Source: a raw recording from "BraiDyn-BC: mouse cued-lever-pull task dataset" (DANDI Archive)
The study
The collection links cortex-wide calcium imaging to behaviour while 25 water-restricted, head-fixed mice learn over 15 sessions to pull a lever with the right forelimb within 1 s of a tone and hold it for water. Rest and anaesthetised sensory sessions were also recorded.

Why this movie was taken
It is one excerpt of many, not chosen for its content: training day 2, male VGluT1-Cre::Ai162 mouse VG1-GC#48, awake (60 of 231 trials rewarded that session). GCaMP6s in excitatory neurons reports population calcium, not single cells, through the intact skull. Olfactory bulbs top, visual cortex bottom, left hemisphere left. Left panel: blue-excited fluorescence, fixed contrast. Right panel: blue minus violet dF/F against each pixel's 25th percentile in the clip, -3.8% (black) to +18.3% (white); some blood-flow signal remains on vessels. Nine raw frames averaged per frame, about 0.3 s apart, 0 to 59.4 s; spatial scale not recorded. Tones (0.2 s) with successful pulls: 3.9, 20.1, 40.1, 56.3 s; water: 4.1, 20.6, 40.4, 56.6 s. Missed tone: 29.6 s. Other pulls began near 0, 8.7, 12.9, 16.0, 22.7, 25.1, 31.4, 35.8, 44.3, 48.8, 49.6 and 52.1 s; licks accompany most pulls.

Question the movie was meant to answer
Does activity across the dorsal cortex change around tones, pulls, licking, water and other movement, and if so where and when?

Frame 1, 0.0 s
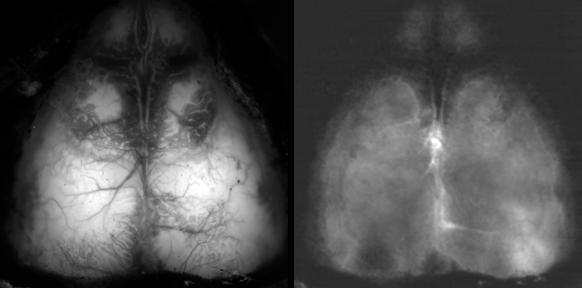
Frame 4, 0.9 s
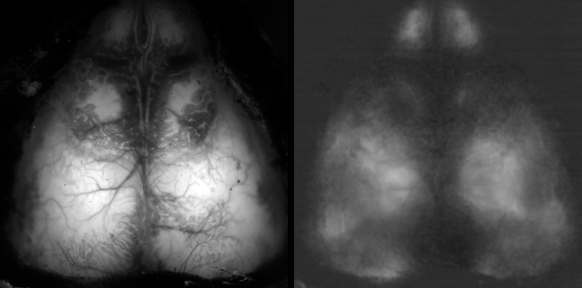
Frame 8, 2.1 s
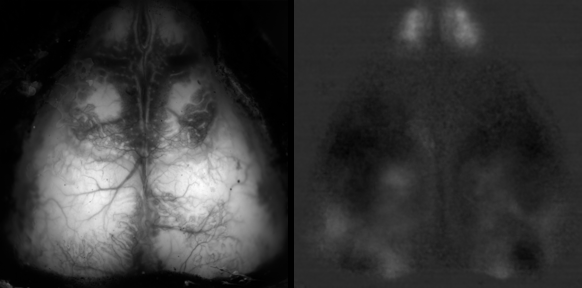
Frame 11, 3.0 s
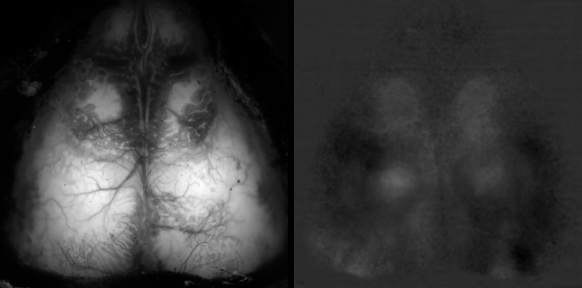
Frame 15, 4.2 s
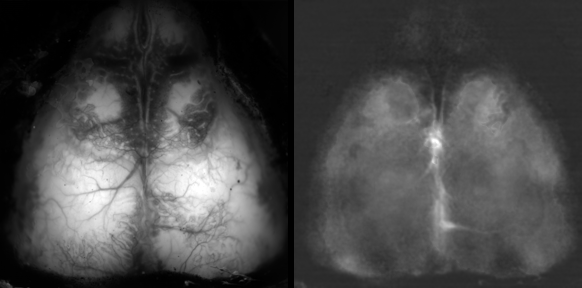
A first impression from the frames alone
Cortical bouts recur about every 4 s, and every tone falls about 4 s after the previous pull. The kymograph shows sensorimotor bouts returning at roughly 3-6 s intervals throughout, separated by dips. From the listed times, all five tones came 3.9-4.5 s after the last pull onset (0 to 3.9, 16.0 to 20.1, 35.8 to 40.1, 52.1 to 56.3, and the missed 25.1 to 29.6 s). Uncued pulls often have similar spacing (8.7 to 12.9, 31.4 to 35.8, 44.3 to 48.8 s). A required lever-free period before the tone could produce the tone spacing by itself. If the mouse also pulls on its own cycle of about 4 s, some early 'successes' may be self-paced pulls that happened to meet a tone. This is inference from one minute, and some intervals are nearer 2.5-3 s.

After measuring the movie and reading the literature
Task rule sets the four-second tone spacing
In this one minute a mouse's movement-related brain activity rises with most lever pulls, about every 4 seconds, and all five tones come about 4 seconds after a pull because the task waits for a lever-free spell, while quick pulls after four of the five tones suggest, without proving it for this mouse, that it was answering them.

What could not be tested comes first. Whether this mouse was answering tones needs the whole session; only one minute with five tones was available, and the clip may be aligned to its first, successful tone. Four fast answers of five is also better than its session average of 60 rewards in 231 trials (p=0.018).

The reader's timing is right. Sensorimotor cortex on both sides brightens in 15 bouts with a median spacing of 4.05 s; 14 of 15 follow a lever pull. Averaging to 0.3 s or the display scale could not create this period. It is not seen in any of five other movies: one other mouse has 6.0 s, another a weak 6.6 s, and the anaesthetised and resting clips, two of them from this mouse, show no clear multi-second rhythm.

Why do all five tones fall about 4 s after a pull? The Methods say the tone waits a random 3–4 s, extended by another 3–4 s if the mouse pulls. From release, the delays are 3.6–4.0 s, and a timer restarted at release fits 15 of 15 pull pairs. So the reader's suspicion of a lever-free rule is supported here. It fits the other task clips less well: 14 of 17 and only 3 of 11 pairs, with delays up to 4.9 s. I cannot say when their timers start.

Were the successes chance meetings? Probably not, but this clip alone is weak. Four of five tones were answered within 0.5 s against one in four expected (p=0.016); without the first tone p is 0.05, and with a cautious hazard 0.24. The support comes mainly from two other day-2 mice, 5/5 and 8/9, which survive both corrections (p=0.010 and 0.00007). Cortex fell rather than rose after the one missed tone.

No internal cycle is required. Simulated mice that pull at random after a 1.5–3 s pause and answer most tones are as regular as this mouse in 38–97% of runs; with a 0.5 s pause, in 1–39%. This shows that a rule plus cue responses suffices, not that it is the cause. One other mouse (CV 0.08) is more regular than most such models and may have learned the wait.

The nearest paper, PMC9671502, already reports pull intervals peaking at a lockout in four of six mice and warns that repeated pulls likely enforce oscillations in widefield signals. Little is left as new. Verdict: a real pattern, mostly a published task rule, useful as a caution against reading a brain rhythm into closed-loop behaviour.

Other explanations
1. Self-paced pulls meeting tones by chance, as the main account of these four rewards: about 15%. For: 11 uncued pulls; only 60/231 trials rewarded that session; p rises to 0.05–0.24 under stricter tests of this mouse. Against: latencies of 0.2–0.5 s, deaf-mouse simulations, and two other mice. The absence of pulls just before tones is NOT evidence: the rule enforces it. Some chance successes elsewhere in the session remain quite possible.
2. The mouse has partly learned the wait (added ingredient, about 30%, not exclusive). For: in rec_16130976 (n=5 uncued pulls) pulls come 3.5–4.4 s after release, just short of tones at 4.3–4.9 s, CV 0.08; clock-free models rarely match (0–8% of runs for dead times up to 2 s). Against: with a 3 s dead time up to 33% match, though such a dead time is itself a learned wait or long pause; here, regularity is ordinary.
3. Intrinsic 0.23 Hz cortical oscillation driving pulls: about 4%. For: residual autocorrelation 0.15. Against: period differs between mice; no clear rhythm in this mouse at rest or anaesthetised (other days); pre-tone change inconsistent: +1.9, -5.8, +0.7, -0.7, +2.3%.
4. Blood flow, averaging or display: about 1%. Flat background, both sides; 0.3 s averaging cannot make a 4 s period. Excerpting could favour the first tone and inflates a one-minute rhythm.

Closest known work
PMC9671502 (opened, passages) is nearest apart from the source: self-initiated pulls with a 3 s lockout under widefield imaging; four of six mice show interval peaks at 3 s, and the authors say neural oscillations are likely enforced by repetitive recent pulls. Same: lockout shapes pull spacing and cortical rhythm. Differs: no cue, trained mice. Left as new: only the cued version, in one minute per mouse.
PMC12307678 (opened): same data; states the rule; no interval analysis seen.
PMC12370711 (opened, passages): cued bimanual pulls, cue 2.5–3.5 s after levers return, added delay after off-window pulls; same kind of rule, different movement.
PMC13738511 / PMC13746218 (opened, abstracts only): phase of a resting cortical rotational mode at cue arrival predicts whether the mouse pulls; dataset not named in the abstract; bears on rival 3, which I cannot test at that depth.
PMC10492837 (opened, passages): self-initiated pulls after 1 s stillness; cerebellar imaging.

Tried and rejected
Dead-time Poisson test (CV 0.26 is low even at 2 s dead time, p=0.02): rejected because that null ignores the tone. Shifting tones earlier by 0.5–1.5 s (0/5 hits): rejected because the rule forbids pulls there. Pre-event ramps as a sign of self-paced intent: inconsistent. Pull-locking of cortex is not shown in rec_16130679 (R2 0.21; rise p=0.18); in rec_16130976 the rise is significant (p=0.006) but peak matching is not (p=0.10). My first simulation used hand-set values; a check sweeps them.

